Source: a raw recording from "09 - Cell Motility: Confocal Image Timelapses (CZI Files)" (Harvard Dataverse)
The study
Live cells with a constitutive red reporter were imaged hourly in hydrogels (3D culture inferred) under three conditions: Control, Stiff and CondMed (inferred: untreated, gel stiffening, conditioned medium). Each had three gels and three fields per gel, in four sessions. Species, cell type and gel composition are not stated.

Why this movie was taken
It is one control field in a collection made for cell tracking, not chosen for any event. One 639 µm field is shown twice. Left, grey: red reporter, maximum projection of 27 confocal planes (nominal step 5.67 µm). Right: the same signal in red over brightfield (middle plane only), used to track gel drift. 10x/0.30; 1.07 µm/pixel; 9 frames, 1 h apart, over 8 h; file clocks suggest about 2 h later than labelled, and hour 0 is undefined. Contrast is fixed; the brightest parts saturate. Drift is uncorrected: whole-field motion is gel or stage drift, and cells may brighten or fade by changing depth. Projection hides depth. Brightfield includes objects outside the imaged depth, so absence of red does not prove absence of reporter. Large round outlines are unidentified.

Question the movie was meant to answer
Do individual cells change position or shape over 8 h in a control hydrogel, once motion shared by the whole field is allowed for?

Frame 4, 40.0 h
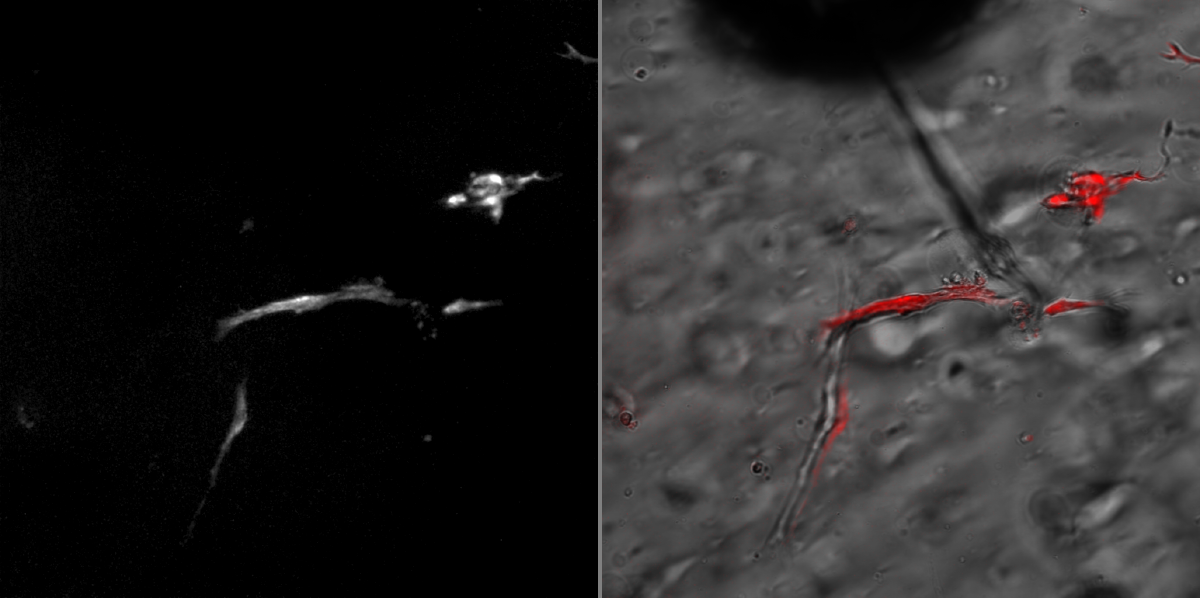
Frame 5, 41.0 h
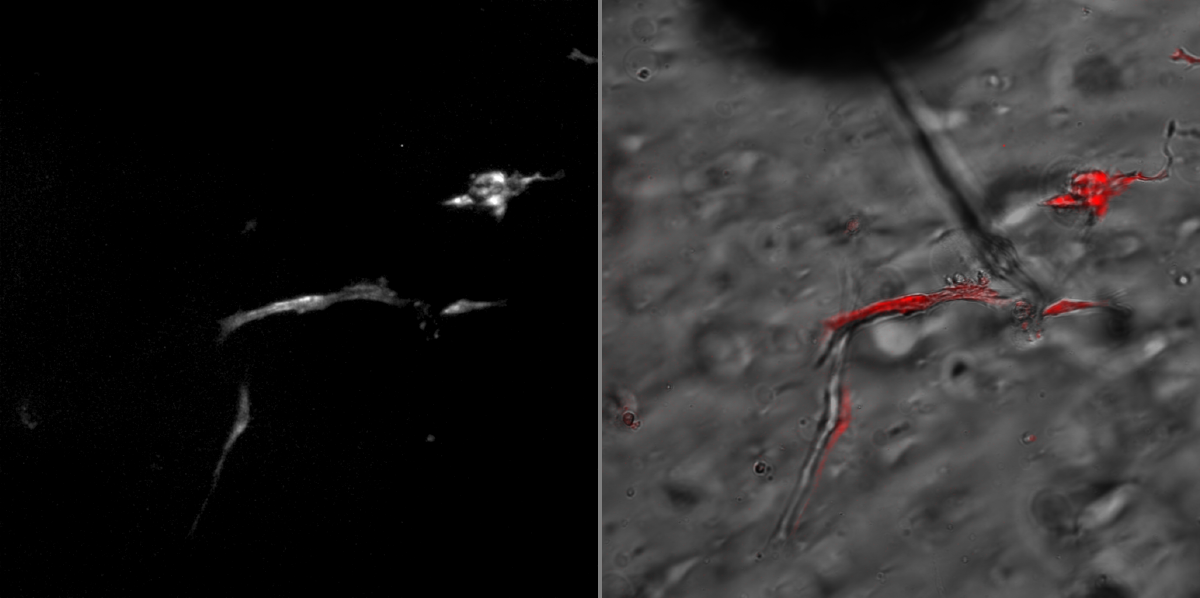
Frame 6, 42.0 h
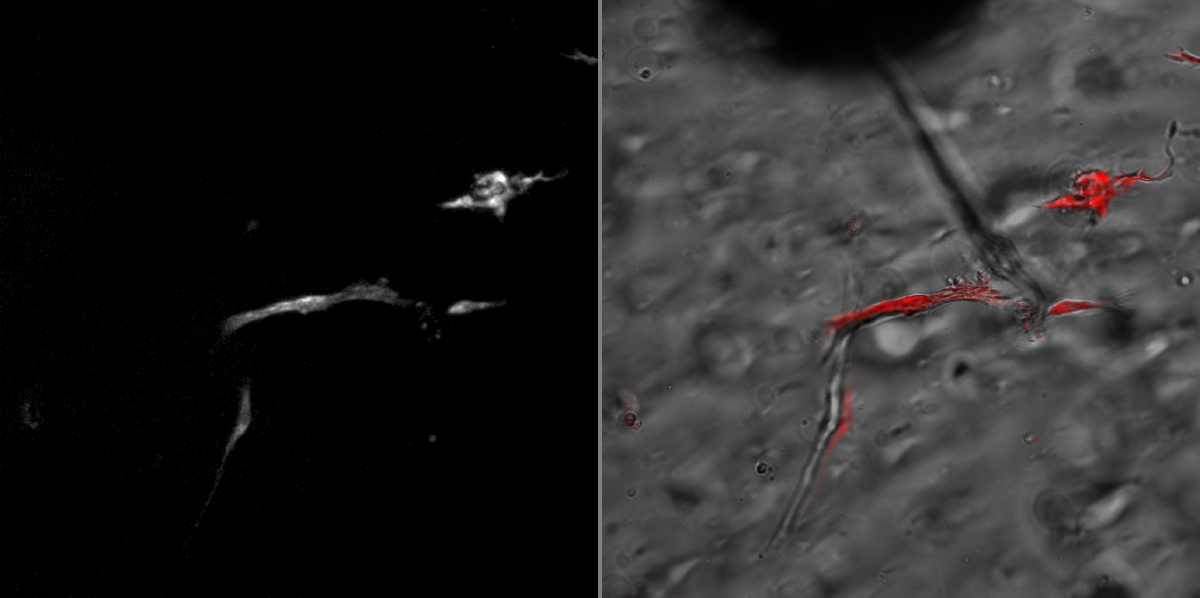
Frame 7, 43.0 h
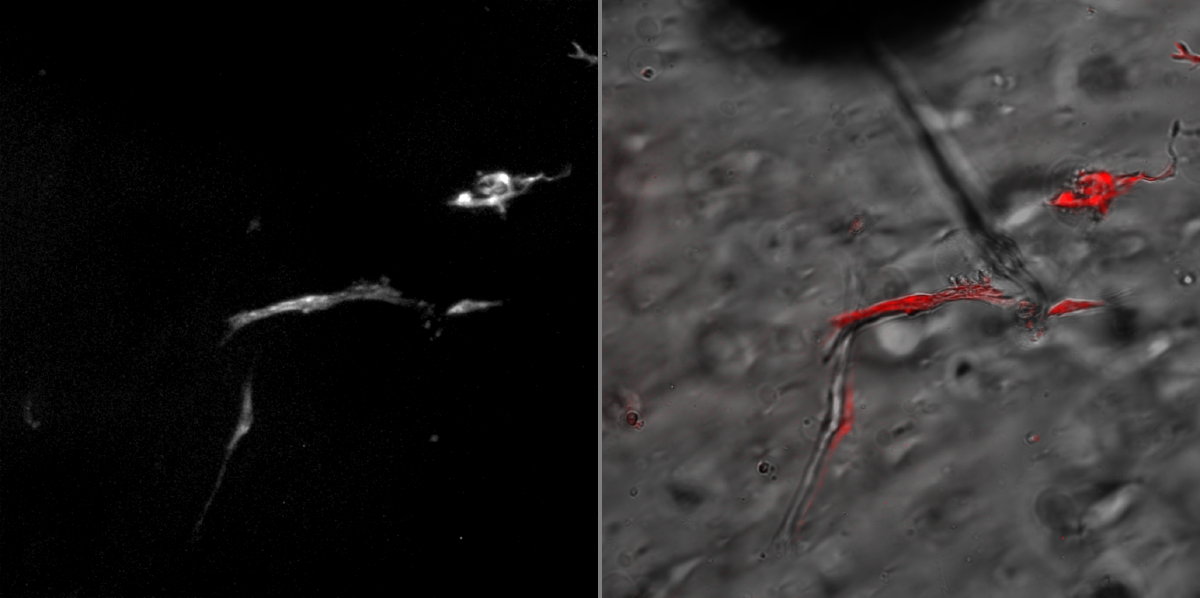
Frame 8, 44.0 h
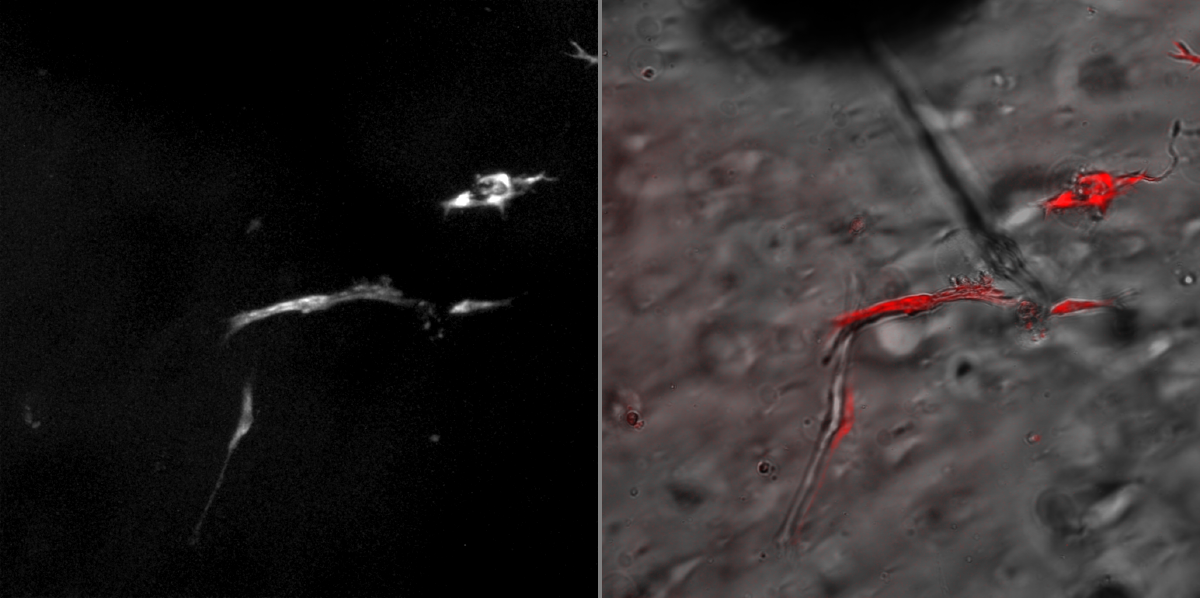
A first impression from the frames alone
A retained thread that cytoplasm fills and leaves, possibly a bridge toward a neighbouring cell. Seen: reporter occupies the kinked process most clearly at 40-43 h, when other signals are dim, and recedes over 44-45 h, when they are bright. The brightfield thread keeps its kinks throughout, so brightness cannot explain the course. Also seen: beyond the filled part the thread curls up toward the forked cell at the field edge, though contact is not shown. Inference: this may be a stable extension or matrix track reused by cytoplasm, a thin process of the other cell, or an intercellular bridge. The field-edge fork is short at 41-42 h, while the thread is filled, which makes coupling worth testing; with one cycle the overlap could be chance.

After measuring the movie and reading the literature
A cell arm creeps along a thread, then retreats
In one cell in a 3D gel, a faint arm tip crept roughly 25 micrometres along a thin thread that was already there and withdrew within two hours while the rest of the thread stayed put; nothing shows that the thread joins it to a neighbouring cell.

What cannot be tested comes first: there are no separate planes, no membrane label and no neighbouring field, so what the thread is, and whether it guides the arm, is unknown. All rests on one thread and one cell.

The first reader saw red fill a kinked thread at 40-43 h and leave by 45 h while the thread stayed. That course is real. With gel drift removed, the tip reached 57 um at 43 h and fell to 34 and 21 um over two hours. Dim frames have less noise, which could flatter them, so every frame was rescaled to one brightness and given the same noise; the tip still went from 30 to 54 um and back to 36 and 21 um. It was not smooth: a wisp reached 41 um at 38 h and withdrew. Brightness changed in the opposite direction, and the 43 h signal would have been obvious at 45 h. The thread stayed in focus.

Two measurements temper the story. Only a faint tail advanced: the 10% point barely moved until it dropped at 45 h, and the 50% point receded. And brightfield was not constant in the filled part. It thickened and grew a spur as red advanced, but at 45 h the spur was present with no detectable red. The thickening favours a fine tip extending along the thread; the empty spur favours a standing process whose cytoplasm varies. I prefer the first at about 75%.

A bridge is not supported. The thread ends on a dark body at least 67 um from the fork's outline, with no red detected in its distal part, and a blurred line then runs rightward. The fork truly shortened at 41-42 h, but the arm peaked at 43 h; one cycle each cannot show coupling. Its prongs regrew in place (overlap 0.54-0.61; 0.08 if shifted), without a visible track between.

Maximum projection could still hide an arm tilting over a separate fibre; red following the bend within about 1 px makes that less likely, not impossible. No frames are averaged, and all nine were used.

Among five other movies, one trace was usable and showed advance without retreat. The record does not discuss this and no paper was found. The nearest paper opened describes membranous fibroblast tracks that other cells follow. What remains new is a single, hour-scale record of one arm tip going out and back along a thread.

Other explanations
1. A standing, reporter-poor process of the same cell in which cytoplasm ebbs and flows (about 20%). For: 45 h spurred line without red; only the low-intensity tail moves. Against: brightfield thickness changes with the red in frames 4-8. Needs a membrane label.
2. Intercellular bridge to the forked cell (about 2%). Against: the thread ends on a dark body at least 67 um from the fork's red outline, from which a blurred line runs to the right edge; no red in the distal thread. A link outside the field is not excluded. 0 of 1 transfer events seen.
3. Fork and arm coupled (about 2%). The fork's shortening is real in red and brightfield (mask 317,321,292,254,196,195,282,315,319 px), but the arm peaks at 43 h when the fork has largely regrown; one cycle each.
4. Brightness, haze, noise or drift artefact (about 2%). Against: matched-noise test and injection.
5. Projection: arm tilting over an unrelated fibre at another depth (about 5-10%, overlapping the above). Against: red follows the bend; thread sharp in the middle plane. Not excluded without planes.

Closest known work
Nearest opened: PMC10431708 (keyword passages). Fibroblasts leave membranous tubular tracks from retraction fibres, on glass and in 3D collagen, which cancer cells follow. Same: a lasting thin structure later used as a path. Differs: membrane-labelled, other cells follow. Left as new: only that one arm tip of a single cell went out and back along such a thread in this gel; the thread's identity is unknown, so even the match is tentative.
PMC8257581 (passages): MDCK cells on printed 1D/2D tracks oscillate over footprints they left. Differs: whole cells, 2D, many cycles.
PMC3857815 (passages): dermal fibroblasts in degradable PEG gels are multipolar. Passages read do not describe thread re-use; cell type here is unknown.
Not opened (abstracts): PMC6342997, cancer cells move on fibroblast protrusions; PMC10980809, microstructures guide 3D migration.

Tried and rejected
Dim-frame bias of the 4 sd threshold: tested by matching gain and noise; course unchanged. Brightness as cause: rejected. Focus loss: rejected. Link to the fork: gap at least 67 um. Whole-fork overlap of 0.80: dropped because the unchanged base inflates it; replaced by 0.54-0.61 for prongs only. Left branch as re-use: weak, 0.30. Trace in control gel 2 field 3: failed. A red speck near the dark body at 37, 38 and 45 h lies about 8 px aside; not assigned.

